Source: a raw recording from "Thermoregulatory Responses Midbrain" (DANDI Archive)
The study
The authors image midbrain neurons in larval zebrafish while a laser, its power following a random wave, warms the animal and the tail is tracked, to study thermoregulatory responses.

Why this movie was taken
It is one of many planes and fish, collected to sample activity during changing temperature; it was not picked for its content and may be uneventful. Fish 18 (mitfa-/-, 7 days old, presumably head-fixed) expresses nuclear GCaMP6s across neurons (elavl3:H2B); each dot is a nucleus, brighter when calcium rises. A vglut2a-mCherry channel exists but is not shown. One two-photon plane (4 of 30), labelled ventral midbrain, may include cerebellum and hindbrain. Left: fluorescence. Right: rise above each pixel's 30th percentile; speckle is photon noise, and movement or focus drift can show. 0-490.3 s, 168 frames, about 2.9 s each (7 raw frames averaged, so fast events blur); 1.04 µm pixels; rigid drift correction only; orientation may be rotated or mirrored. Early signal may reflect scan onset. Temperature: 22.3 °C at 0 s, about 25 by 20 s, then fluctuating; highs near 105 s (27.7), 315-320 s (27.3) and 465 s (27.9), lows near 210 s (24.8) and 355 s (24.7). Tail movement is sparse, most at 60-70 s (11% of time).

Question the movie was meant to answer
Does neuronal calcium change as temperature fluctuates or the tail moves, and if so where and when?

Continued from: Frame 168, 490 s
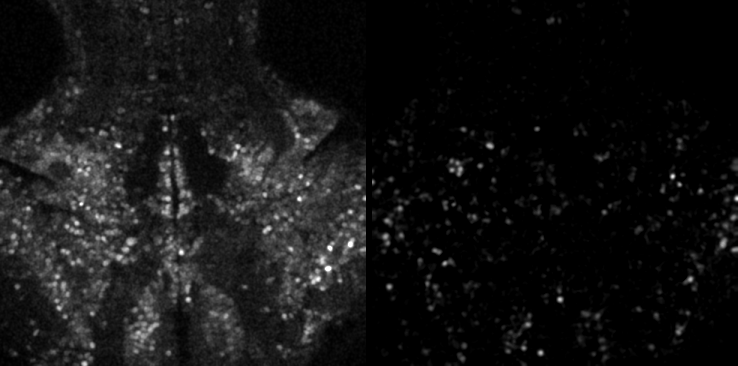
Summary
Neurons firing admit calcium, which H2B-GCaMP6s reports from their nuclei over seconds. At 0 s (22.3 °C), many lateral neurons were elevated, most densely on the rosette's side; most of this was lost by 6-9 s, probably a response to scan onset. After that, the most repeatable activity was a distributed set of neurons: the narrow region's paired columns, medial cells on both sides and the outer corners. They brightened together near 21, 68, 106, 153-156, 173, 185, 223, 235, 250, 290, 315, 379, 436, 461 and 482 s, in or beside periods of tail movement, and lost roughly half their rise with each 3 s frame.

Other groups kept their own timing. A far-lateral cluster rose only around the strongest movement, at 68 s, and decayed by 94 s. Medial neurons began at 94 s, and lateral groups opposite the rosette fired near 308, 399-429 and 458-484 s. The rosette was active on and off from 112 s. True displacement of the brain was clearest at 65, 267 and 484 s, with brief blur at 232 s.

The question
Yes for the tail, not convincingly for temperature. Of 478 nuclei followed, 53, on both sides, peaked in the ten-second periods with more tail movement, even without the 60-80 s episode; shifting the timing gave two at most. During these bursts tissue brightened far more often than it dimmed, whereas slow depth drift did both about equally. The same columns and corners light up with tail movement in another fish of this study. Firing is therefore the likeliest cause, though small displacements may add to it, and ten-second tail averages cannot show which came first.

No population followed temperature. During the nearly movement-free cooling at 332-373 s activity thinned, and it kept thinning as rewarming began. About 19 nuclei correlated with temperature more than expected by chance once the movement-linked part was removed, but their signals shared slow changes with the tissue, so heat-driven shifts are not excluded. Groups near warm peaks differed in site or timing. The loss at 0-9 s also occurs in a fish held at 22.2 °C, so scan onset suffices.

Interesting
1. The movement-linked set spans both sides and the paired columns, which may be medial hindbrain; swim-related firing there and in the midbrain tegmentum is known (PMC4841782). It could carry motor commands, sensory feedback or arousal. Confidence is fairly high in the link, low in its role. Compare active swims, fictive swims in paralysed fish and passive tail bends, with faster imaging.

2. The rosette falls quiet around movements, at about half its usual signal, and nearly triples over the next 12 s. Its tissue stays in place, so inhibition during swimming is plausible, but it was also silent for long spells without movement. Confidence is moderate. Trace each nucleus in 3D through many timed bouts.

3. The far-lateral cluster joined only the strongest movement and lies mainly on one side. It could reflect a directional or vigorous bout; a tilted plane could also make it look one-sided. Confidence is moderate that calcium rose, low for side bias. Compare left and right tail bends of different strength in volumes.

